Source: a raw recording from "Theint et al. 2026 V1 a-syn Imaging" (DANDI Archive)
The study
Lewy body dementias involve alpha-synuclein aggregates in cortical neurons and impaired visual perception. The authors inject primary visual cortex (V1) of Thy1-jRGECO1a mice with alpha-synuclein pre-formed fibrils, which seed aggregates, or a control solution, and image the awake mice through a cranial window over the following months.

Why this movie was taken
It is one of many recordings collected to compare spontaneous and visually evoked activity; nobody chose it for what it shows, and it may be uneventful. The mouse is awake, head-fixed, facing a black screen, 4 months after injection; the file does not say which injection. Two-photon imaging of upper-layer V1; jRGECO1a (shown in grey) brightens when neurons fire and does not report aggregates. Left: fluorescence. Right: same field, rise above each pixel's 30th percentile in this clip (dF/F, black 0%, white +60%); faint flickering grain is photon noise. The clip is 59.6 s of a longer recording: 150 frames, 0.4 s apart, each averaging 4 raw frames taken at 10 Hz, so fast events are blurred. Pixels 1.1 µm, each panel about 410 µm wide. Frames were rigidly aligned; motion in depth remains and bleaching was not corrected. The picture may be rotated or mirrored.

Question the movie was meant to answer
Which neurons or processes, if any, change in brightness without a visual stimulus, and when, where and how often?

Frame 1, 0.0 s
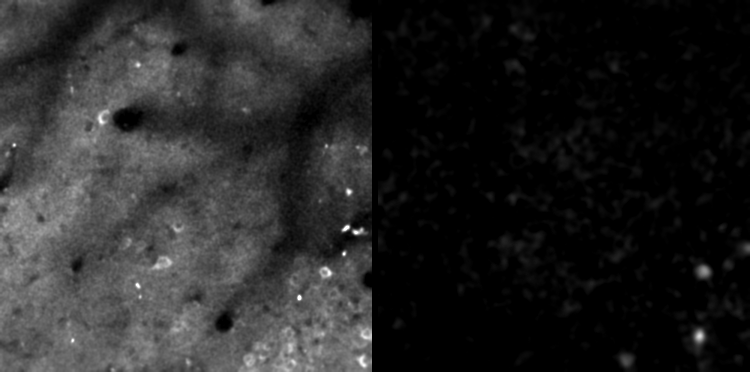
Upper-layer visual cortex is mostly quiet at this moment, with activity confined to a few neurons in one cell-rich corner. There, cell bodies appear as rings because jRGECO1a fills the cytoplasm but is largely kept out of the nucleus. Elsewhere the even glow is neuropil, the mesh of dendrites and axons, with few somata; the plane probably tilts from layer 1 into the top of layer 2. Blood vessels carry no indicator, so penetrating vessels appear as dark holes, and the broad dark bands are probably shadows of surface vessels. The small, intense puncta could be indicator accumulated in lysosomes or autofluorescent lipofuscin; they cannot be read as alpha-synuclein.

When a neuron fires, calcium enters through voltage-gated channels, binds jRGECO1a and brightens it, then is cleared over hundreds of milliseconds or longer. With a black screen, such signals should reflect recurrent cortical input and arousal more than patterned vision. The recording asks which cells do this and how often, four months after fibrils or control solution.

At least two of the soma-sized dF/F spots coincide with ringed cell bodies, so these neurons have raised calcium already; when they began firing is unseen. The neuropil shows only noise-level grain, with no sign of a field-wide event.

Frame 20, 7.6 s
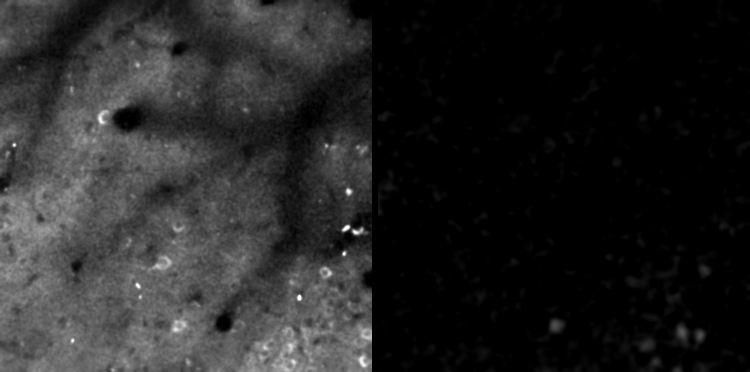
Activity in upper-layer V1 stays sparse and brief, and it moves among neurons rather than persisting in one set. The two brightest cells at the start, the ringed neuron at the edge of the cell-rich corner and an inner corner neuron about 70 µm from it, dim within about a second, consistent with calcium clearance after spiking. Each then fires again on its own: the inner neuron at 4.8 s while the rest of the field is dark, and the edge neuron at 5.2 s, so both probably fire in repeated bouts.

From about 2.0 to 3.6 s a faint rise covers the whole field, then disappears. This could be shared neuropil input, perhaps linked to arousal, but brain motion could look similar. Near its end, at 3.2–3.6 s, a mid-field soma that bears a process brightens by about a fifth. A small patch of neuropil beside it is still lit at 4.0 s as the soma fades, possibly dendrites of that cell or of its neighbours.

At 7.2 s a soma in the cell-poor region near a penetrating vessel brightens by about a fifth while tissue around it stays quiet, favouring a small burst. It is weaker at 7.6 s, when a few corner neurons are weakly active.

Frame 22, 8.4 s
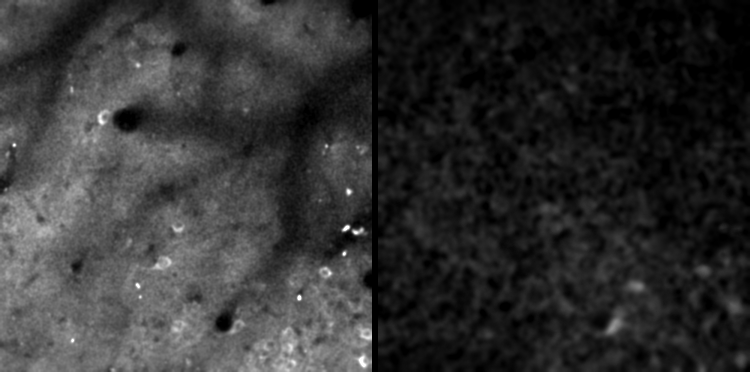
Activity in upper-layer V1 passes to cells around a penetrating vessel. The weak soma signals seen at 7.6 s, in the corner and in the ringed cell of the cell-poor region, are nearly gone by 8.0 s. Calcium clearance can manage that: in other Thy1-jRGECO1a mice the signal halves in 110–180 ms after visual responses (PMC6181368), well within one frame here.

At 8.4 s a cell hugging the far side of the vessel brightens by about a quarter above its surroundings. Its curved outline is already faintly visible and the vessel beside it does not move, so firing explains the signal better than displacement; the streak-like shape follows from a cell pressed along the vessel wall. A compact spot between the vessel and the cell-rich corner rises by a similar amount. It has no clear ring, so it could be a small soma or a dendrite.

A faint rise also covers the whole field, resembling the one at 2.4 s. Shared neuropil input linked to arousal is possible. No visible structure changes with it, although a small movement in depth cannot be excluded.

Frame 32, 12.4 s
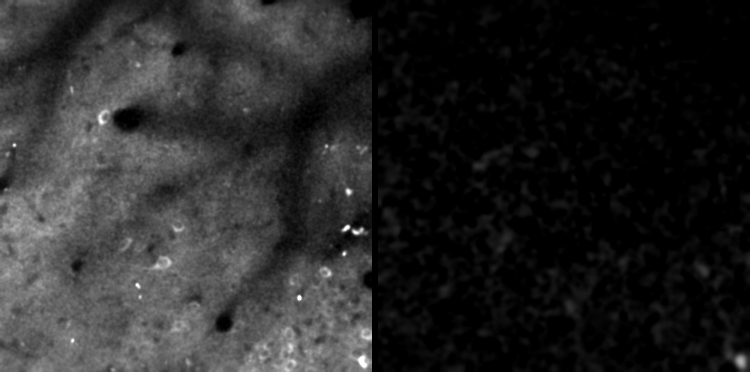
One neuron fires strongly enough to light its dendrites, then upper-layer V1 goes through a short, loosely synchronized episode. At 8.8 s the crescent-shaped soma beside the upper penetrating vessel flashes together with a forking process. Both fade sharply by 9.2 s and are at baseline by 9.6 s. The soma and vessel keep their positions, so this is probably spiking that spread back into the dendrites rather than tissue movement.

At 9.2 s several corner neurons and the surrounding neuropil rise together, consistent with shared excitatory drive, possibly arousal-related. A cell between the lower vessel and the corner and the ringed cell in the cell-poor region peak at 9.6 s, rising by about 40–45% as the corner calms; the latter is weak by 10.4 s, as expected from calcium clearance.

The ringed neuron at the corner's edge fires again from 10.8 s, peaking at 11.2 s while the neuropil stays quiet, and the inner corner neuron joins it at 11.2 s. The edge neuron brightens again slightly at 12.0 s, so it probably spikes more than once. One cell at the extreme corner remains elevated from 9.6 to 12.4 s, probably from continued firing.

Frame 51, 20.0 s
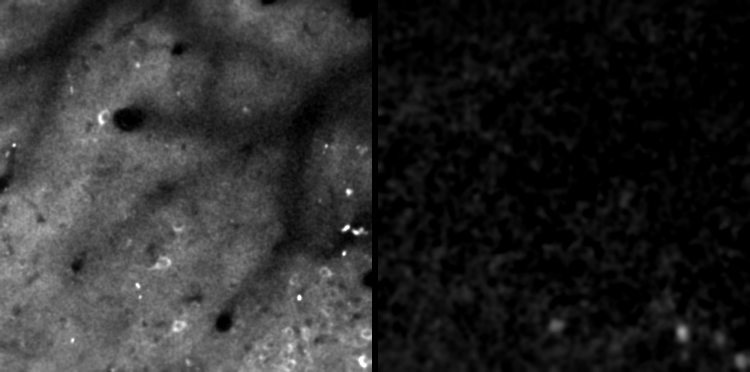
Firing in upper-layer V1 remains sparse and is handed between neurons. A faint, diffuse rise spans much of the neuropil from 13.6 to 14.8 s and could be weak shared input. At 14.4 s a corner cell close to the edge neuron brightens alone, and at 15.2 s the inner corner neuron fires.

The ringed neuron at the corner's edge then rises from 15.6 s, peaks at 16.0 s and is back near baseline by 17.2 s. This is its third visible bout, after 5.2 and 11.2 s; three bouts do not establish a rhythm. The cell-poor-region neuron peaks at 16.8 s, over 40% above baseline and stronger than at 9.6 s, and the inner corner neuron is bright again at 16.8–17.2 s. Overlap with staggered peaks suggests loosely shared drive.

From 17.6 s the cell hugging the penetrating vessel brightens again, peaks at 18.0 s and is gone by 18.8 s. A repeat at the same place, fading stepwise beside a stationary vessel, favours firing. By 20.0 s the cell-poor-region neuron and two or more corner neurons are bright against quiet neuropil, probably low-rate spiking.

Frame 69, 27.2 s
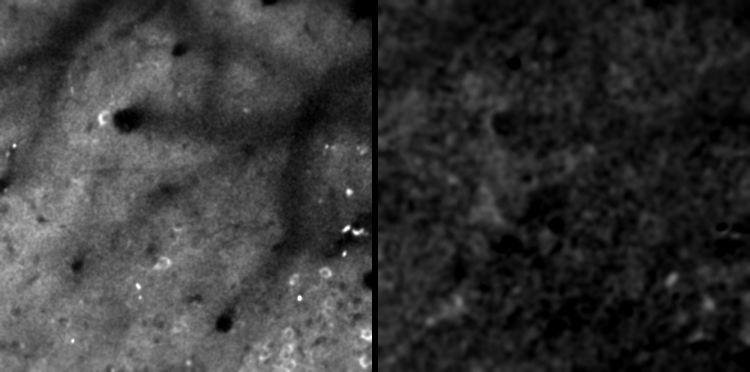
Upper-layer V1 falls nearly silent, then has its strongest local firing so far. The neurons bright at 20.0 s are near baseline by 21.2 s and the whole field is quiet at 22.4 s. At 23.6 s a faint rise spans the neuropil with three corner neurons, possibly shared input. From 24.4 s the recurrent responder, the ringed neuron at the corner's edge, brightens again. It is intense from 24.8 to 25.6 s, at least three-quarters above baseline, and still raised at 26.4 s. A thin process beside it brightens too, probably a dendrite carrying the same calcium rise. This fourth bout lasts over two seconds, so it probably involved sustained spiking.

Also at 24.8 s, mid-field neuropil overlapping the patch seen at 4.0 s lights up with fine branches, while the process-bearing soma below it stays at baseline. This suggests dendritic or axonal activity whose parent cell is not in view.

At 26.8–27.2 s the imaging plane really shifts in depth: structures change across the field, the cell-poor-region ring vanishes and another soma near the corner sharpens. I would therefore not read this diffuse rise, or that soma's signal, as firing.

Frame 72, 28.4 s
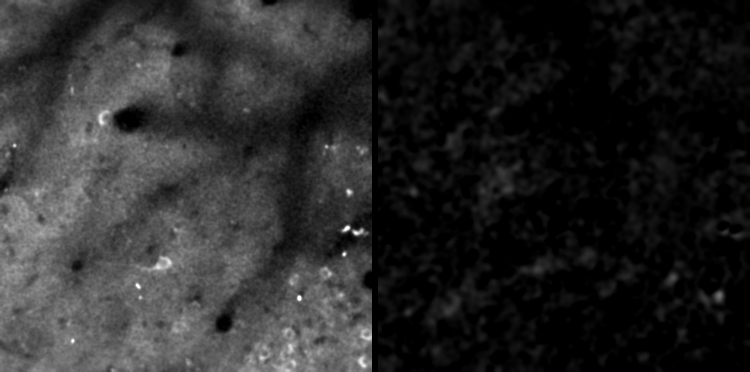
Upper-layer V1 settles back toward baseline, with only weak, local activity left. The diffuse rise seen at 27.2 s fades stepwise and is nearly gone by 28.4 s. Its last remnant is an irregular neuropil patch below the upper penetrating vessel, which changes shape as it dims. A decline over about a second would fit calcium clearing from dendrites and axons after shared input, but also the plane moving part of the way back toward its earlier depth.

A compact, soma-sized signal in the cell-rich corner is the best candidate for firing. It is weak at 27.2 s, peaks at 27.6 s while most of the surrounding tissue darkens, and is dimmer at 28.0 s, as expected from a short burst. At 28.4 s a spot lies slightly to one side, so a neighbouring cell may be active or the tissue may have shifted.

The mid-field soma and its thin process sharpen by 28.4 s with only a faint dF/F rise, which could be refocusing or the first few spikes of a new bout.

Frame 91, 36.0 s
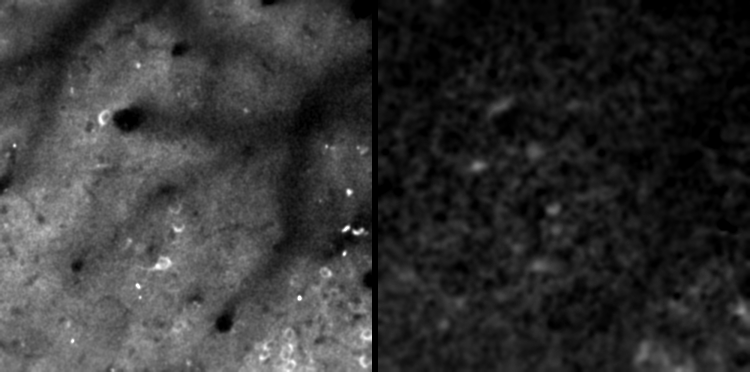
One mid-field neuron now dominates upper-layer V1, firing in at least two strong bursts. Calcium rises in its soma from 29.2 s and in several radiating dendrites by 29.6 s, as expected when spikes spread back into dendrites, though synaptic input could contribute. Soma and dendrites peak together near 30.4 s. Both then decline, the dendrites further, until the soma is about half as raised at 32.4 s. At 33.2 s soma and dendrites flash again about as strongly as before. The dendrites fade by 33.6 s and the soma nears baseline by 34.8 s.

The relit dendrites show that they had not simply left the plane. The soma's two-second decline is much slower than the 110–180 ms half-decay reported for this indicator in other Thy1 mice (PMC6181368), so some spiking probably continued between the bursts. The plane drifts in depth over these seconds, but not in step with the two flashes. A faint neuropil rise accompanies the onset, so shared input may have helped recruit the cell.

One extreme-corner cell is also bright at 32.0 s. At 36.0 s corner cells and scattered mid-field somata rise weakly with the whole field, and a streak along the upper vessel's edge suggests some movement.

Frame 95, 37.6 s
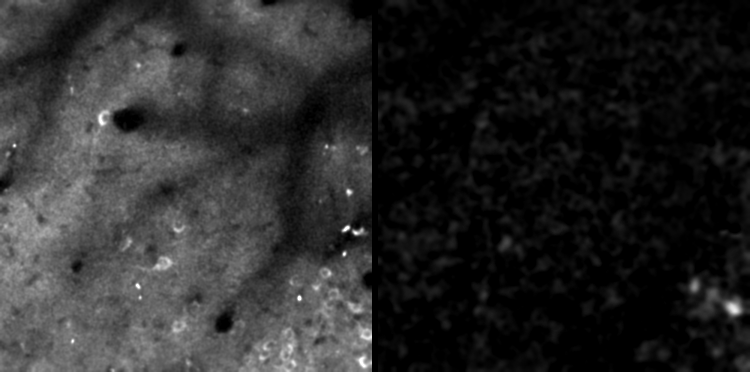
Upper-layer V1 goes through another brief, loosely shared episode, from which one corner neuron emerges as the main active cell. At 36.4 s calcium rises in two corner neurons and in mid-field somata, one being the process-bearing cell. That cell's process brightens too, and both drop sharply by 36.8 s, so this looks like a much shorter burst than its earlier ones. The two corner neurons are dimmer by 36.8 s, also consistent with brief firing. An upper mid-field soma and a small elongated cell stay raised through 36.8 s.

At 36.8 s a diffuse rise, the strongest of the clip at about a tenth, spans the neuropil and mostly collapses within 0.4 s. Shared input is possible, since this indicator clears that fast in other Thy1 mice (PMC6181368), but a small movement in depth could contribute. At 37.2 s the soma beside the upper penetrating vessel brightens weakly, as does the soma near the lower one.

By 37.6 s most of the field is quiet, yet an outer neuron of the corner stays strongly bright from 37.2 s, about half above its baseline. The contrast with its surroundings makes sustained firing the likely cause.

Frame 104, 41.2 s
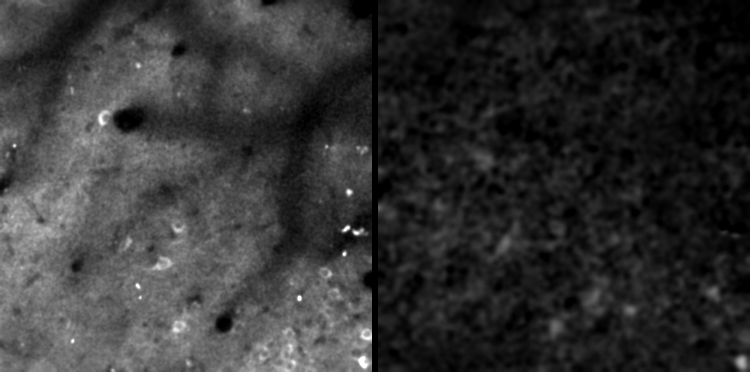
Firing in upper-layer V1 passes between a few single neurons while the neuropil is almost silent, then a diffuse rise returns. The outer corner neuron bright at 37.6 s stays raised through 38.8 s, dips at 39.2 s as its neighbours brighten, and is strong again at 40.0 s, which suggests renewed spiking rather than one slowly decaying transient. Other corner cells join at 40.0 s, and most of the corner is quiet by 40.8 s.

The soma near the lower penetrating vessel rises from 38.0 s, peaks near 38.8 s and fades over about a second. Its ring was already visible at 37.6 s, so firing explains this better than refocusing.

A compact mid-field spot at 40.8 s is gone by 41.2 s. It lies where the upper mid-field soma was raised at 36.4 s, so the same cell may have fired again briefly.

The neuropil brightens from 40.8 to 41.2 s, mostly in the cell-poor region, together with a small elongated mid-field cell. Shared input is plausible; the structures in view do not change measurably with it, though a slight movement cannot be ruled out.

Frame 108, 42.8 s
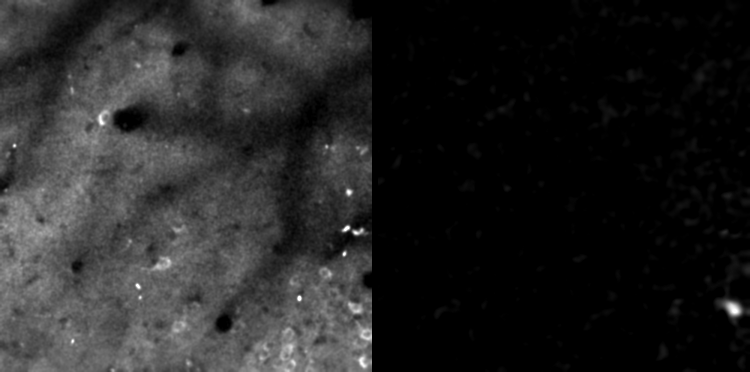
The outer neuron of the cell-rich corner, already active from 37.2 to 40.0 s, fires again and becomes the dominant active cell in upper-layer V1 while shared activity dies away. Its calcium starts to rise at 41.6 s, is strong at 42.0 s, dips at 42.4 s and is strong again at 42.8 s, when almost everything else is at or below baseline. A field-wide brightening cannot explain that contrast, and the structures in view stay steady, so two bursts are likely. The small elongated mid-field cell rises weakly at 41.6 and 42.4 s, when the corner neuron is weaker.

At 42.0 s a thin streak runs to the outer neuron's soma, probably its dendrite carrying the same calcium rise. A larger, branching neuropil signal appears at the same moment near the lower penetrating vessel. Both have faded by 42.4 s. The branching signal is probably dendrites or axons, and its parent cell cannot be identified.

The diffuse rise of 41.2 s falls gradually and then drops sharply at 42.8 s as the raw neuropil dims, as expected if shared input waned, though movement could contribute.

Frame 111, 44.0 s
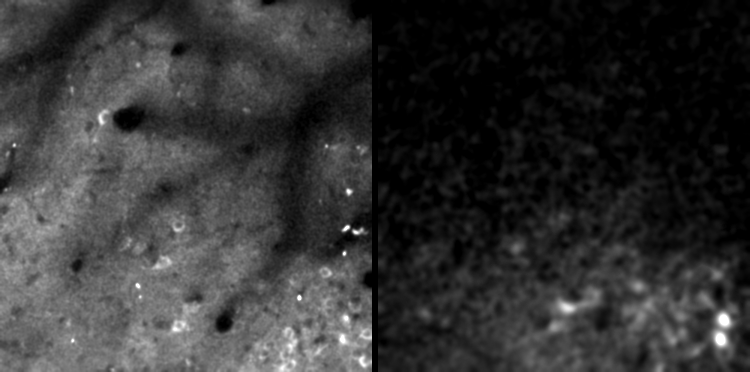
Activity in upper-layer V1 spreads from one neuron to other corner cells and adjoining tissue, as the plane also shifts in depth. The outer corner neuron stays bright at 43.2 s, dims by 43.6 s and is near baseline by 44.0 s, consistent with calcium clearance.

Meanwhile the soma near the lower penetrating vessel rises weakly at 43.2 s and more strongly at 43.6 s with a short process, probably a dendrite. The plane returns toward its earlier depth at 43.6 s, which may sharpen this cell, but its rise had already begun and it peaks about 40% above baseline, favouring a new bout. By 44.0 s it is weaker, and a crescent beside it, next to a small dark vessel profile, has become brighter. The plane is steady between these two frames, so the crescent is probably a dendrite or small cell that is active.

Neuropil rises steadily around these cells while the far side stays quiet, suggesting local shared input. At 44.0 s two neighbouring corner spots appear abruptly, about 70% above baseline, after the plane has settled, so firing is more likely than refocusing.

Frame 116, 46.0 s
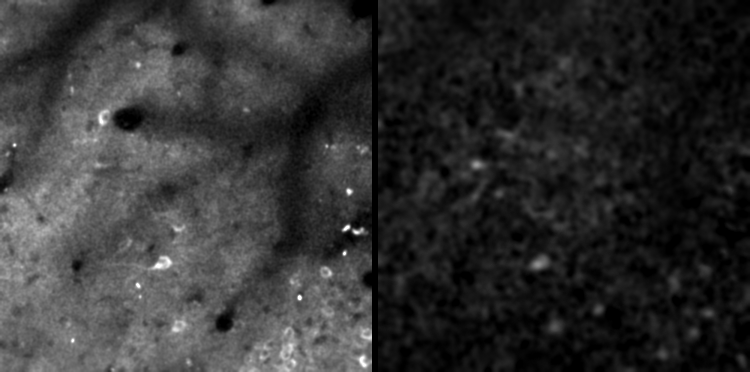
Firing passes from the cell-rich corner to the process-bearing mid-field neuron of upper-layer V1. The two corner spots and the crescent by the lower vessel are still bright at 44.4 s, when the plane briefly jumps back in depth, so their signals do not depend on focus. Another ringed corner cell brightens at 44.4 s, and all are much weaker by 44.8 s, in keeping with brief, staggered bursts.

A compact signal between the lower penetrating vessel and the corner, where a spot appeared at 8.4 s, strengthens from 43.6 s, peaks at 44.8 s at nearly 80% above baseline and is much weaker by 45.2 s. So large a rise, decaying over two frames, is firing. It lacks a clear ring, so it could be a small or partly focused soma or a dendrite.

At 45.2 s calcium rises sharply in the process-bearing neuron's soma and dendrites. The dendrites are near baseline by 46.0 s while the soma is still fading, a shorter bout than its bursts near 30 and 33 s. The soma near the lower vessel fires again at 45.6 s.

At 46.0 s fine processes below the upper penetrating vessel brighten with faint neuropil; shared input or slight refocusing could explain them.

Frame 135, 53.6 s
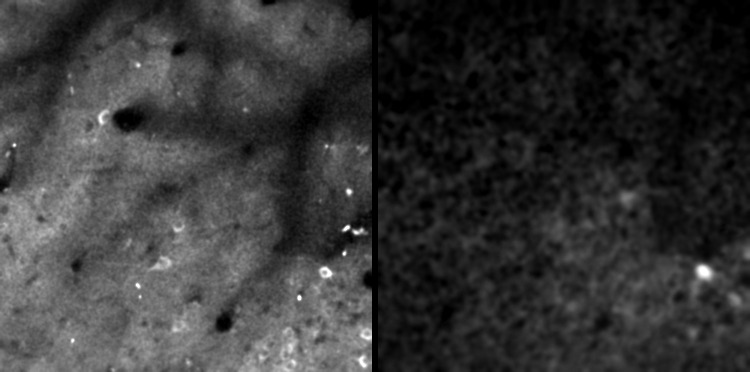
Two neurons flanking the lower penetrating vessel fire together, and after a near-silence the recurrent edge neuron fires again. The cell-poor-region soma builds from 46.8 s and peaks at 47.6 s, about 50% above baseline. In the same frame the curved cell hugging the vessel's other side flashes to about 60%, then fades over about a second, as calcium does after a burst. The vessel does not move, so both are firing. Their simultaneous peaks, about 65 µm apart, suggest shared input.

At 49.6 s fine mid-field branches brighten, probably dendrites or axons. The cell-poor-region soma is raised again at 51.6 s and the outer corner neuron at 52.0 s.

By 52.4 s calcium is near baseline across most of the field. At 53.6 s the ringed edge neuron is intensely bright, its fifth clear bout after 5.2, 11.2, 16.0 and 24.8 s; the much longer gap argues against a regular rhythm. Neuropil rises with it across the corner and adjoining mid-field, suggesting local shared input. Few neighbouring somata match its rise, which favours real spiking. A small mid-field spot, also lit at 49.6 s, returns without a visible soma, perhaps a dendrite from a deeper cell.

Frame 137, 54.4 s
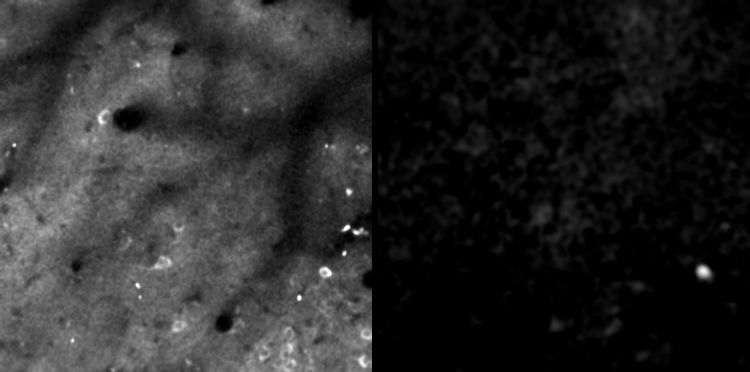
The recurrent responder at the edge of the cell-rich corner keeps its calcium high while the tissue around it falls quiet. Its soma is brighter at 54.0 s than at 53.6 s, nearly 70% above baseline, and only slightly dimmer at 54.4 s. This indicator loses half its signal in 110–180 ms in other Thy1 mice (PMC6181368), so spiking must have continued past the onset. A faint thin line reaching the soma at 54.0 s resembles the process seen at 24.8 s and is probably a dendrite.

The shared neuropil rise weakens by 54.0 s. At 54.4 s the corner and adjoining tissue drop to or below baseline, so a field-wide brightening cannot explain this neuron's signal; waning shared input would explain the drop. The soma near the lower penetrating vessel and the cell across that vessel are only weakly raised, too little to be sure of firing.

The mid-field spot from 53.6 s fades. The compact signal between the vessel and the corner that flared at 44.8 s returns in the same place at 54.0 s and weakens by 54.4 s, so this source fires repeatedly, although it still shows no clear ring.

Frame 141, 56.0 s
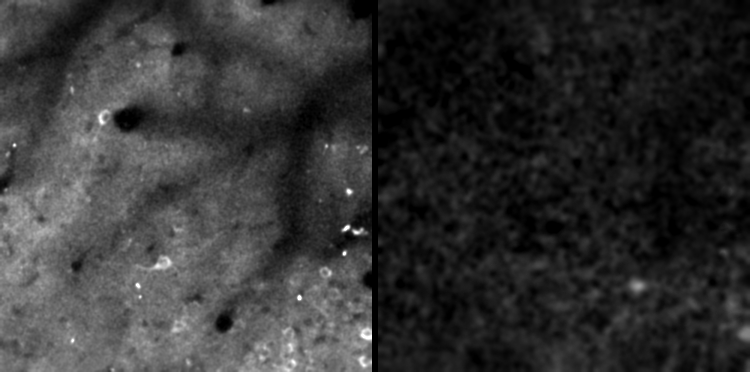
The recurrent responder at the edge of the cell-rich corner stops firing and clears its calcium. Its soma dims stepwise from 54.4 s, is down to about a third of its peak rise by 55.2 s and is near baseline by 55.6–56.0 s, while its ring stays visible. That favours calcium clearance over loss of focus. A decline of more than a second is slow for this indicator, so a few spikes probably continued as the burst ended. A small spot beside the soma at 55.2 s could be its dendrite or a slight displacement.

Only brief activity follows in other cells. One corner soma brightens at 55.6 s and is gone by 56.0 s, when another at the corner's outer margin rises. The compact signal between the lower vessel and the corner, last seen at 54.0–54.4 s, returns more strongly at 56.0 s. It still has no clear ring, so it may be a dendrite or a small out-of-focus soma.

The diffuse rises at 55.2 and 56.0 s alternate with a dark field, and the process-bearing soma brightens weakly at 55.6 s when the field is dark. Brief shared input or tissue movement could produce the field-wide alternation; this recording cannot separate them.

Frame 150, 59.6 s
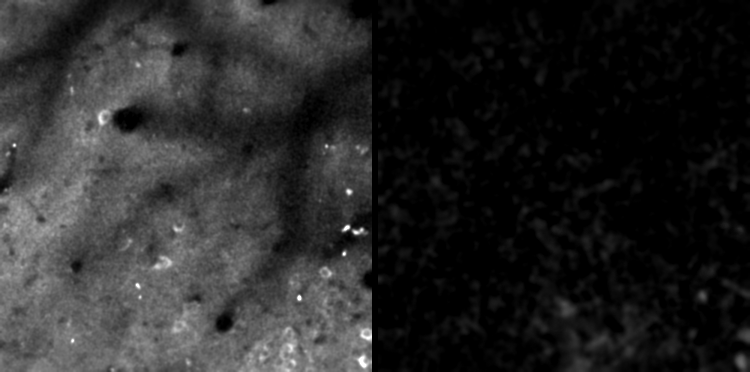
Upper-layer V1 ends the clip nearly quiet after one more diffuse episode. At 56.4 s a neuropil rise of about 7% spans the field, strongest on the side nearer the corner, with several corner neurons modestly raised; it has halved by 56.8 s. Brief shared input would fit, though movement is not excluded. The compact signal near the corner is gone by 56.8 s, when the process-bearing neuron's soma rises by over a quarter and its process slightly, probably a short burst.

A nearby elongated cell is weakly raised at 57.2 s, and fine crossing branches below the process-bearing cell brighten at 57.6 s, probably dendrites or axons. Both have faded by 58.4 s. A diffuse rise at 59.2 s collapses by 59.6 s. Against that dark field, an outer corner neuron and tissue around the lower vessel-side soma remain slightly raised, perhaps from low-rate spiking.

Over the minute, spontaneous firing was sparse and irregular, with a small set of neurons in the corner, beside the vessels and in mid-field active repeatedly. This clip alone cannot tie that pattern to fibrils or control solution.

